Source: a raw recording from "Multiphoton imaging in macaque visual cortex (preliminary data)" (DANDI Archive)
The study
Visual cortex (V1/V2) of living pig-tailed macaques was labelled by viral vector with the calcium indicator GCaMP6s and imaged by two- or three-photon microscopy at several depths, while gratings of varied direction and spatial frequency were shown to measure visual responses.

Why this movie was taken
It is one of several recordings from different animals and depths; nobody chose it for what it shows, and it may be uneventful. Male macaque 134, 4 years old; AAV(PHP.eB)-CAG-GCaMP6s; two-photon (920 nm), one plane 350 µm deep. The single grey panel is GCaMP6s fluorescence, brighter when calcium rises in cells and their processes; fine flickering grain is imaging noise. Throughout, a grating is shown for 2 s about every 4.0 s (12 directions, 6 spatial frequencies, 0.16 to 5.12, unit unstated); the onset and identity of each are not known. The clip runs 0 to 59 s in 201 frames (about 0.3 s each), an excerpt of a longer recording. Two raw frames are averaged per frame, then a 3-frame running mean and 1.8 px smoothing, which blur brief or small changes. No motion or bleaching correction; fixed contrast; the clock is estimated. Scale not recorded; the scan was resampled to a square, and the picture may be rotated or mirrored.

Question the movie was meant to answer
Does fluorescence in this plane change during repeated grating presentation, and if so where and when?

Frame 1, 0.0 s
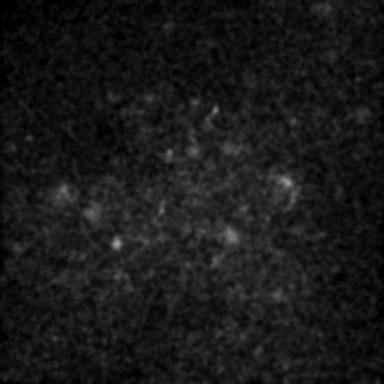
This plane cuts through the superficial cortex of a living macaque, probably layer 2/3 at 350 µm, where excitatory and inhibitory neurons sit in a dense neuropil of dendrites and axons. In other work, many V1/V2 neurons fire selectively for a grating's direction and spatial frequency. Spikes open voltage-gated calcium channels, and calcium binding brightens GCaMP6s within a few hundred milliseconds and fades over a second or more, so a responsive cell should flare with some gratings and not others. CAG is not neuron-specific, so some labelled cells could be glia.

At the start, the tissue is mostly dim, with no widespread strong calcium signal. A few soft patches are probably cell bodies. One larger profile lights up as a partial rim around a dimmer centre, as expected for a soma whose nucleus excludes the indicator, though a curved process could look similar. Short thin streaks are probably stretches of dendrite or axon, and faint haze, strongest in the middle, probably comes from neuropil. The compact bright spot in the close-up could be a process cut end-on, a small cell, or autofluorescent lipofuscin. One frame cannot separate active cells from those simply holding more indicator; only changes over time can.

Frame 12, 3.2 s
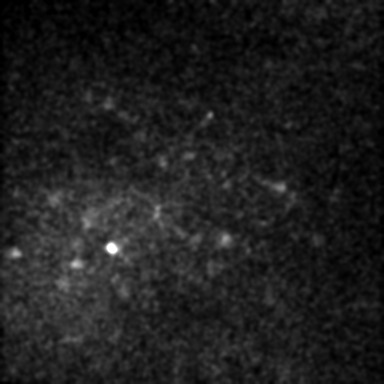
A local group of neurons and the neuropil around it now raises calcium together, after the previous activity has died down. Until about 1.8 s the haze and most of the soft patches fade, a pace that fits GCaMP6s decaying after an earlier response. The compact spot then brightens steeply, saturating by 2.7 s, and by 3.2 s two smaller neighbours and a broad surrounding haze have brightened too, while the opposite side of the field changes much less. This flare makes inert lipofuscin an unlikely explanation for the spot; it is probably an active soma or large dendrite.

The haze probably sums calcium in many axons and dendrites, plus out-of-focus cells. Such a patch would suit macaque cortex, where neighbours often share orientation preference, but a link to a grating onset is unproven. The tissue also sways slightly, so some new profiles may have moved into focus, though sway alone poorly explains the regional rise. The earlier rimmed profile now shows as a compact body with a thin process tapering away from it, which suits a soma and its proximal dendrite, although the nucleus-like dim centre is no longer clear.

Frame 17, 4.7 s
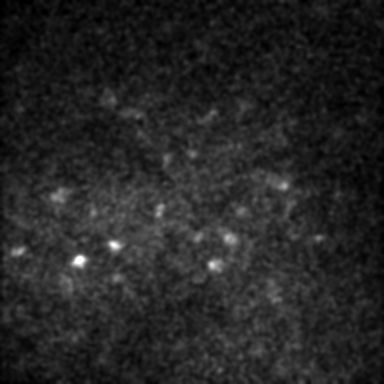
The local response now peaks and subsides, with its members out of step. The neighbour of the first bright spot, dim at 3.2 s, climbs steeply to display saturation by 3.8 s and stays bright, while the first spot shrinks and dims from about 4.1 s. Drift would move both together, so their opposite trends point to separate calcium signals, probably two neurons that began firing about a second apart. Differing inputs, or different phase preferences if the grating drifts, could cause the lag.

The surrounding neuropil haze is strongest around 3.5–3.8 s, then falls, suggesting that shared local input has weakened while GCaMP6s decays slowly. Roughly two seconds of elevation would suit one grating, but its timing remains unknown.

Across the field, another compact profile brightens from about 4.1 s, and faint haze spreads there. A second group may be becoming active, through an offset or spontaneous response, though a small focus shift could contribute to the profile's rise.

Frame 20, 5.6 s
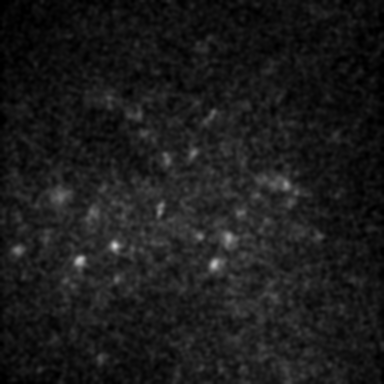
A second ensemble across the field reaches its peak just as the first winds down. The haze there, still climbing at 4.7 s, crests at 5.0 s about half again as bright as at 4.1 s, while the haze around the first pair is already thinning. The compact profile there peaks at 5.0–5.3 s, and several cells near it, including the one with the tapering process, crest at about 5.0 s, so many neurons and their processes took part. Calcium therefore rose first in one patch of neuropil and about a second later in the next, as expected if the two patches receive different inputs, or if the second answers a later part of the stimulus.

By 5.6 s haze is falling across most of the plane, and both members of the first pair have dropped from near saturation to moderate brightness. Firing has probably slackened, so pumps and exchangers clear calcium and the ion leaves GCaMP6s; in mouse V1, virally expressed GCaMP6s averaged about half a second to half-decay after gratings [PMC4177405], close to the pace here. Several thin streaks, probably neurites, hold their brightness, which argues against a loss of focus or excitation light as the main cause. The quieting would suit the gap between gratings, but one cycle cannot establish that.

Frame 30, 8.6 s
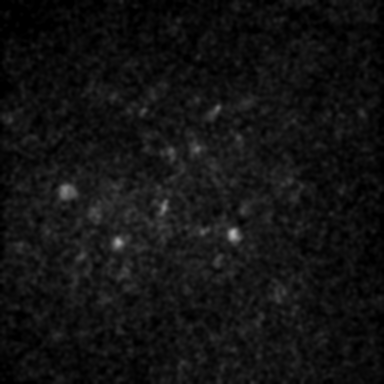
Calcium lingers in a few cells while most of the plane goes quiet. One of the bright pair rebounds slightly near 6.2 s before slowly fading, while its partner sinks almost to background by about 7.1–7.7 s. Across the field, the previously brightest profile declines as its neighbour, already moderately bright, climbs by about a third to a peak around 7.1–7.7 s, then partly decays. Opposite changes within each pair favour separate calcium signals over a shared shift in focus.

A larger rounded profile, probably a soma, had dimmed with the earlier haze; it brightens again from about 6.3 s, peaks near 7.5 s and remains fairly bright at 8.6 s. Neuropil haze keeps falling, with only a slight slowing around 7 s, so activity looks confined to fewer cells.

These small recoveries come roughly 4 s after the first rise, fitting the grating cycle. A new grating driving only a few neurons well could explain them, but the rebounds are modest, and two episodes cannot exclude spontaneous firing.

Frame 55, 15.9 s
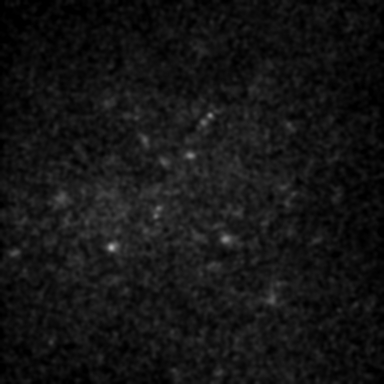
The active cells mostly quiet down, then a patch of neuropil becomes active again. The large rounded profile, probably a soma, fades gradually from 8.6 s to a faint blur by 12.4 s, and the brightest compact profile across the field also dims, mostly by about 12.4 s. Firing has probably fallen while calcium is cleared, but several seconds is slow for GCaMP6s decay alone, so tapering firing or the soma slipping out of focus may contribute.

By 14.8 s, haze rises beside the soma and more faintly through the upper centre of the plane, crests about 15.6 s and remains at 15.9 s, while the compact profiles on both sides of the field brighten modestly. The soma recovers only briefly and partly, so the haze probably reports input axons and dendrites, or out-of-focus cells, more than this cell's own spiking. A grating preferred by that neuropil could explain it, and weak responses in between would fit selectivity, but onsets remain unknown.

The tissue keeps swaying, and short neurites shift between single and beaded or doubled forms, so their changes more likely reflect motion than calcium.

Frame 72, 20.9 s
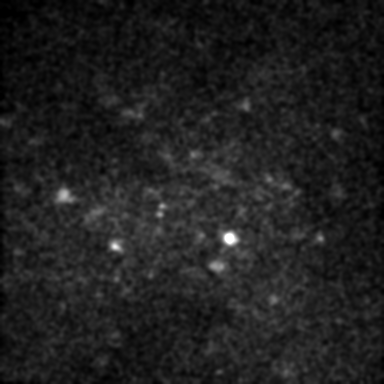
The same patch of neuropil is recruited again, and a second wave then rises on the other side of the plane. The haze seen at 15.9 s is largely gone by 16.8 s, so that episode was brief. By 18.3 s it has rebuilt in much the same place, cresting near 18.6 s, and the compact profile at its edge climbs to near saturation by 19.2 s, then eases. The two steepest rises lie a little under 4 s apart, close to the grating cycle, so successive gratings may have driven this patch, although spontaneous activity remains possible.

Between 20.1 and 20.9 s, a profile across the field flares to saturation, its lower neighbour brightens, and haze starts rising around them, while the first patch holds its level. The large rounded soma beyond the first patch also lights up. These neurons follow the first haze by more than two seconds but rise almost together with the haze on their own side, so they probably share its input rather than lagging it. They could be answering grating offset, or a stimulus preferred by that side of the plane.

A streak-like neurite vanishes at the same moment, so sway may alter some weak profiles; it poorly explains a saturating flare and a broad rise of haze, where calcium has probably risen.

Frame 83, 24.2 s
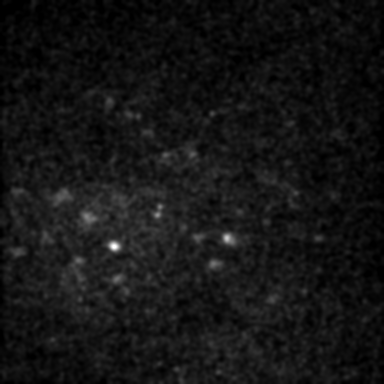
Activity passes from one neighbourhood back to the other. The saturated cell's lower neighbour climbs to a peak at 21.5–22.1 s, while diffuse haze spreads around and above this pair at 21.5 s. The flare therefore probably included local neuropil, rather than just isolated cells. The pair then fades, the lower member faster, as does the distant profile, probably as firing drops and calcium is cleared.

As they decline, the compact profile on the other side brightens from 22.4 s and saturates at 23.0–23.6 s. Haze and several faint, probably somatic profiles rise around it, then the haze thins by 24.2 s. These opposite trends, with the beaded neurite still visible, argue against a change in excitation light or one shared focus shift.

The compact profile's peaks at about 19.2 and 23.3 s are one grating cycle apart. Visual drive is plausible, with the other group perhaps responding to offset or holding different preferences, but unknown onsets leave spontaneous alternation possible.

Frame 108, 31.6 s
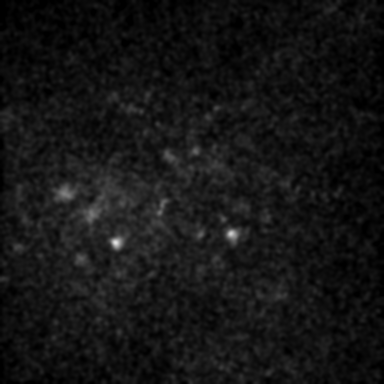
The two neighbourhoods that had been trading activity now rise together within a plane-wide neuropil response, which weakens the idea that they alternate. The plane falls to its quietest at about 25.4 s, when the compact profile and the cell across the field are both dim. Haze then builds slowly and, from about 28 s, jumps across nearly the whole plane to a crest at 28.6–28.9 s, about double the trough, before falling within half a second or so. Both cells reach near saturation with it, and probable somata, the lower neighbour and a profile near the far margin brighten to a smaller degree. Common visual drive or a shared change in cortical state could recruit such a broad set of axons and dendrites at once. In mouse V1, neuropil fluctuations unrelated to the stimulus are also coherent over at least 200 µm [PMC5519560].

Nearby neurites change form but keep about the same brightness through the dip at 25.4–26.6 s, so a loss of focus is unlikely to explain it.

By 31.6 s haze returns around the probable somata beside the compact profile, suggesting renewed local input, and both cells are fairly bright. The crest near 28.7 s comes about 5.4 s after the one at 23.3 s, so the 4 s grating cycle is not matched neatly here.

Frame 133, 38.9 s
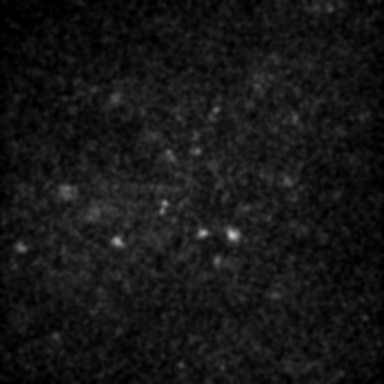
The joint rise continues briefly, and then the two neighbourhoods separate. At 32.4–33.0 s the compact profile is near saturation, the cell across the field climbs with it, and haze rises modestly across the plane, about 4 s after the previous crest. By 33.6–33.9 s the haze and the cell across the field have both dropped. That cell then flares to saturation by 35.4 s and stays bright to 37.8 s before easing. Meanwhile the compact profile holds a fairly steady brightness to about 35 s, falls to a moderate level by 36 s and dims further by 37.8 s. At 35.4 s fainter haze spreads again and a profile at the plane's margin brightens, so that flare probably included broader input, with different cells favoured.

The cell's inner neighbour stays weak at first, strengthens gradually from about 36 s and is brightest at 38.9 s as the cell declines, suggesting different drive or tuning.

The neurite is similarly beaded at 33.9 and 38.9 s, suggesting similar focus, yet the compact profile is dimmer and the inner neighbour brighter at the later time. Calcium changes therefore probably outweigh tissue motion here. A new grating could explain the handover, but its timing remains unknown.

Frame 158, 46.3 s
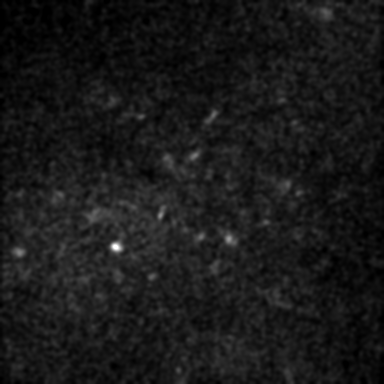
Activity now moves through more of the plane than the two neighbourhoods followed so far. The cell across the field flares to saturation at 40.1 s, then eases as the compact profile climbs to saturation by 44.0 s. Meanwhile, haze and a soft profile rise near one margin at 40.1–41.3 s. By 42.5 s haze has shifted to the opposite, central part of the plane, and it is broad at 43.7–44.0 s. Different populations of axons and dendrites are probably being driven in turn, as successive gratings could do in cortex with clustered preferences, though onsets remain unknown.

By 45.1 s the haze collapses, nearly halving in about a second, and all three compact cells dim. The fall in diffuse signal fits reduced input and calcium clearance. The neurite turns streak-like but keeps its brightness, so loss of focus is unlikely to explain the cells' dip. At 46.3 s the compact profile saturates and haze returns around it, while the other two cells recover only partly. This supports renewed, selective local calcium entry.

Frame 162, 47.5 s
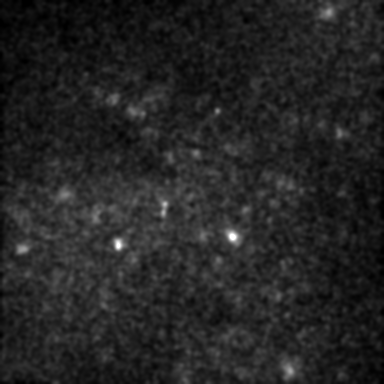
Neuropil calcium now rises over most of the plane, and the two neighbourhoods are bright together again. Haze about doubles between 45.4 and 47.5 s in every part of the plane, cresting 3.8 s after the crest near 43.7 s, so a new grating may have driven many axons and dendrites at once. The compact profile stays bright throughout, softening only briefly near 46.9 s, while the cell across the field climbs from moderate brightness at 46.6 s to saturation by 47.2 s. Profiles at two opposite margins and a probable soma beside the compact profile brighten as well. The cell's inner neighbour barely rises above the haze and remains weaker than at 38.9 s, so its own drive is probably lower now.

The neurite turns from streak-like to beaded and another streak shrinks to a dot, so tissue motion changes how thin structures look. The plane has swayed every two seconds or so, probably with breathing, yet haze has shown little dependence on the sway. A small shift of the optical plane may sharpen the cell's rise, but it cannot readily explain a plane-wide doubling.

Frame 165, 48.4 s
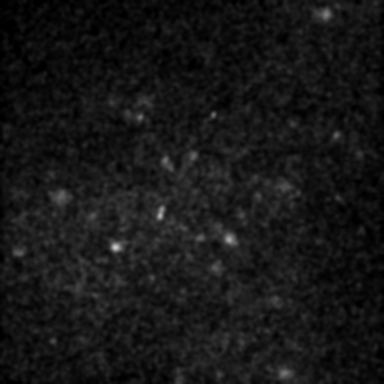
The brief joint activity is ending, first in the neuropil and the cell across the field, then in the compact profile. Haze thins through the central plane from 47.8 s and is much fainter by 48.4 s. The cell across the field drops from saturation to moderate brightness by 48.1 s, while the compact profile falls more slowly and has dimmed clearly by 48.4 s. Input and firing have probably slackened, letting pumps and exchangers clear calcium, with the compact profile's neuron perhaps firing slightly longer.

The neurite is still beaded at 47.8–48.1 s, when the haze and that cell are already fading, and it is bright when it merges into a streak at 48.4 s, so a focal change is unlikely to explain the decline. The haze also collapsed near 45.1 s, so the plane has now risen and fallen twice at close to the 4 s grating interval. The cell's inner neighbour stays faint, showing no new handover.

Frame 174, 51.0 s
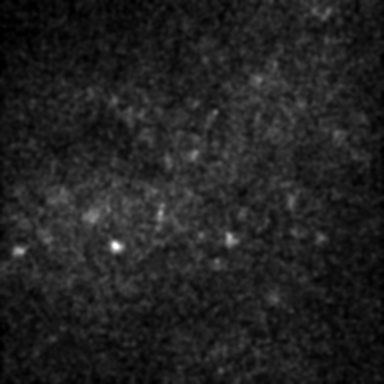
Shared synaptic input has probably returned after a short lull, recruiting far more neuropil than a single neighbourhood. The plane stays fairly quiet to 49.3 s; then haze builds from 49.6 s and crests at 51.0–51.3 s. It looks conspicuous first around the compact profile, where the tissue is brighter to begin with, but most parts of the plane pass half of their rise within about half a second of one another near 50.1 s, and the largest gain is on the opposite side. The input therefore arrives almost together across the plane rather than spreading from one spot. The compact profile, dim at 49.0–49.6 s, climbs to saturation alongside it, and a probable soma beside it and a profile at the near margin brighten too. Meanwhile, the cell across the field stays dim to about 50.2 s and recovers only partly, and its inner neighbour remains weak, so recruitment is selective.

The neurite doubles at 50.1 s and other profiles change shape, so tissue motion makes individual small profiles uncertain. Yet haze grows as the neurite blurs, so calcium has probably risen in many axons and dendrites. The crest comes 3.5–4 s after the last, fitting the grating cycle without proving it.

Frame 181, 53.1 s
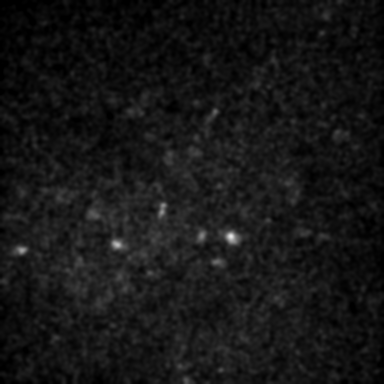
The broad neuropil response is ending, and activity passes again from the compact profile's neighbourhood to the cell across the field. Haze stays widespread to about 51.6 s, then thins across most of the plane by 53.1 s, while the probable soma beside the compact profile and the profile at the near margin dim too. Shared input has probably fallen. The haze lasted roughly two seconds, a span that suits one grating plus GCaMP6s decay, though its timing remains unknown. A fainter patch lingers on the other side of the compact profile, so input probably did not fall evenly.

The compact profile holds near saturation to 51.9 s, then falls to moderate brightness by 52.8–53.1 s. The cell across the field climbs to near saturation by 52.5 s, and its inner neighbour emerges as well. Offset responses or different tuning could explain their lag behind the haze. The neurite changes from paired dots to a streak between 51.9 and 52.5 s, so a focal shift may contribute, but opposite trends in separate cells still favour real calcium changes.

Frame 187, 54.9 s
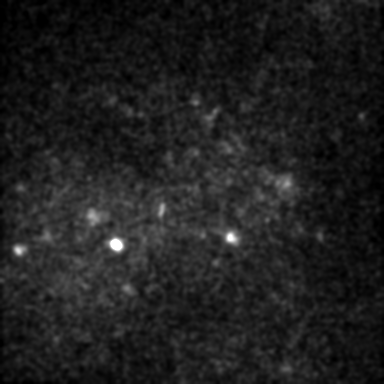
Synaptic drive probably returns to this patch of cortex after a lull of roughly a second. The compact profile starts brightening by 53.7 s and saturates by 54.3 s, while haze builds around it from 54.0 s and the probable soma beside it brightens. By 54.6–54.9 s the haze extends through the centre and a soft patch on the far side lights up, with the profile at the near margin also recovering. The far side passes half of its rise about half a second after the compact profile's side, too long for conduction along cortical axons alone, so it was probably driven later or by different inputs.

The cell across the field dims until 54.0 s, then rebounds, whereas its inner and lower neighbours stay weak, so recruitment remains selective. The neurite switches between streak and paired dots at 54.3–54.9 s without the haze or compact profile falling, which favours calcium over focus.

This rise comes about 4 s after the one near 50 s, but its order differs: the earlier response rose almost together across the plane, while this one is staggered. The repeated interval strengthens the case for grating drive, though onsets remain unknown.

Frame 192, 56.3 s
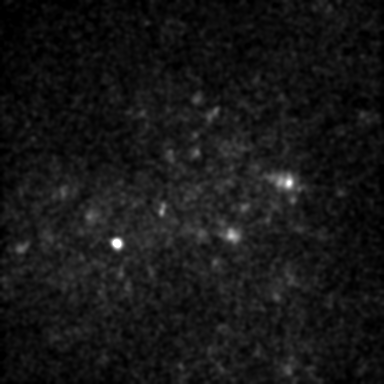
Calcium in the neuropil across this patch of cortex peaks and then falls, while one neuron on the far side outlasts it. Neuropil haze is broadest around 55.2–55.5 s and mostly gone by 56.3 s, so it again lasts roughly two seconds. Input and firing in many axons and dendrites have probably fallen, as they would after a grating ends. The probable soma beside the compact profile and the profile at the near margin fade too, while the compact profile stays near saturation.

The far-side patch sharpens into a compact body with a tapering extension, brightest at 55.5–55.8 s and still bright at 56.3 s. It is probably a soma and proximal dendrite filling with calcium, and it lies where the rimmed profile was seen at the start. It peaks a few tenths of a second after the haze, so later or stronger firing, or slow clearance of a large calcium load, could explain its persistence.

The cell across the field holds until about 55.8 s, then dims and broadens, so defocus may contribute. The neurite also changes form, but the far cell's persistence argues against a plane-wide loss of focus.

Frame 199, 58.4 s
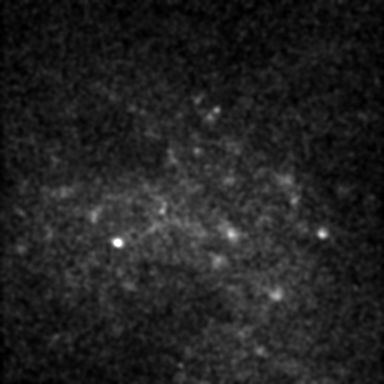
Neuropil calcium rises again at close to the 4 s grating interval, but with a different set of neurons. After 56.3 s the plane quiets: the compact profile, the far soma with its tapering process and the cell across the field all dim by 57.2 s, as firing probably drops and calcium is cleared. By 57.8 s the compact profile is back near saturation and haze is returning, becoming broad through the centre and lower far side by 58.4 s. Most parts of the plane pass half of their rise within a few tenths of a second of one another, suggesting shared input. Faint strands within the haze, running from beside the compact profile, are probably active neurites.

The far soma stays dim, while the lower neighbour, a cell beyond it and a compact profile near the far margin brighten. That would fit a new grating with different preferred cells, the compact profile's neuron being more broadly tuned.

Neurites change form between 57.2 and 58.4 s, so focal shift may reveal some profiles, but it poorly explains the widespread haze. Counting the crests near 43.7, 47.5, 51.3 and 55.4 s, this is the fifth rise in a row at roughly this interval. The regularity favours visual drive, though cycles without known onsets cannot prove it.

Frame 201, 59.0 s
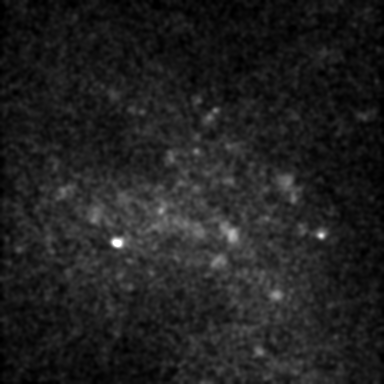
This patch of cortex is still in its latest response, with the drive holding through the centre and perhaps starting to ease. Neuropil haze stays broad to 58.7 s and is only slightly thinner by 59.0 s, about a second after it began returning, so many axons and dendrites probably still hold raised calcium. The compact profile remains saturated, which would hide any further change in that neuron. The cell across the field, its lower neighbour and the profile near the far margin soften modestly.

The strands beside the compact profile stay visible at 58.7 s but blur into a diffuse band by 59.0 s, as the paired-dot neurite merges into a streak. Small axial motion therefore probably explains much of the softening, and the strands are less secure as individual neurites.

The clip ends before this response decays, so its duration cannot be compared with the roughly two-second episodes near 50 and 54 s.

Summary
In this patch of macaque cortex, synaptic input and spiking probably let calcium into neurons and their processes, where GCaMP6s brightens; calcium then clears over about a second or more. Activity came in brief, patchy episodes. One neuropil patch and its compact profiles flared at 2.7–4 s, and a second patch across the field crested at 5.0 s. After a quiet spell, neuropil rose near 15.6 and 18.6 s, swapped sides at 21.5 and 23.3 s, and rose almost plane-wide at 28.7 s. Weaker rises near 33 and 35.4 s and one near a margin at 40.7 s followed. From 43.7 s, broad rises crested near 43.7, 47.5, 51.3, 55.4 and 58.7 s, with troughs between; the last was still high at 59.0 s. The neuropil and cells joining each rise differed, as expected if mixed inputs reach neurons with different preferences. The tissue swayed about every 2 s, probably with breathing. This changed the look of thin structures but explained little of the haze or of the main cells' changes.

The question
Yes, fluorescence changes while gratings are being shown; whether the gratings cause it is only partly answered. It changes in compact profiles, probable somata and neuropil, mostly through the central band, though some episodes reach the margins. The clearest evidence is the 2.7–5.6 s sequence, the plane-wide rise at 28.7 s, the opposite trends of separate cells at 3.8–4.7 and 33.9–38.9 s, and the haze crests from 43.7 s on, each close to twice its neighbouring troughs. Those five crests lie about 3.3–4.1 s apart. Over the whole clip the haze also has a rhythm near 3.95 s, modestly above chance, though some intervals are irregular and extra peaks occur. The sway does not account for it. This favours visual drive, but without onset times the movie cannot show that gratings caused any rise, or reveal tuning. Saturation, blurring and residual motion prevent precise measurement of single cells.

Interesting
First, the compact profile joined most neuropil rises in its own neighbourhood, including all five late ones, while its companions changed. It may belong to a broadly tuned neuron, perhaps an inhibitory one, or be a dendrite sampling local input. Confidence is low. Aligning motion-corrected traces to stimulus identity would test its tuning, and a z-stack or interneuron marker its identity.

Second, the two sides of the plane sometimes responded in turn: the far side crested about a second after the first at 5.0 s, and it crested at 21.5 s between the near-side crests at 18.6 and 23.3 s. The cell across the field also rose as haze waned at 52.5 s. Offset responses, different tuning or successive stimuli could explain this. Confidence is high that the sides differ, low for the cause. Varying grating duration should shift true offset responses.

Third, recruitment was sometimes staggered and sometimes nearly simultaneous. Near 54 s the far side passed half of its rise about half a second after the compact profile's side, whereas near 50 and 58 s most of the plane rose within about half a second. Different gratings may engage different inputs, or cortical state may vary. Confidence is moderate for the timing, low for the cause. Faster, motion-corrected imaging over many trials, with blank trials and eye tracking, would distinguish these.

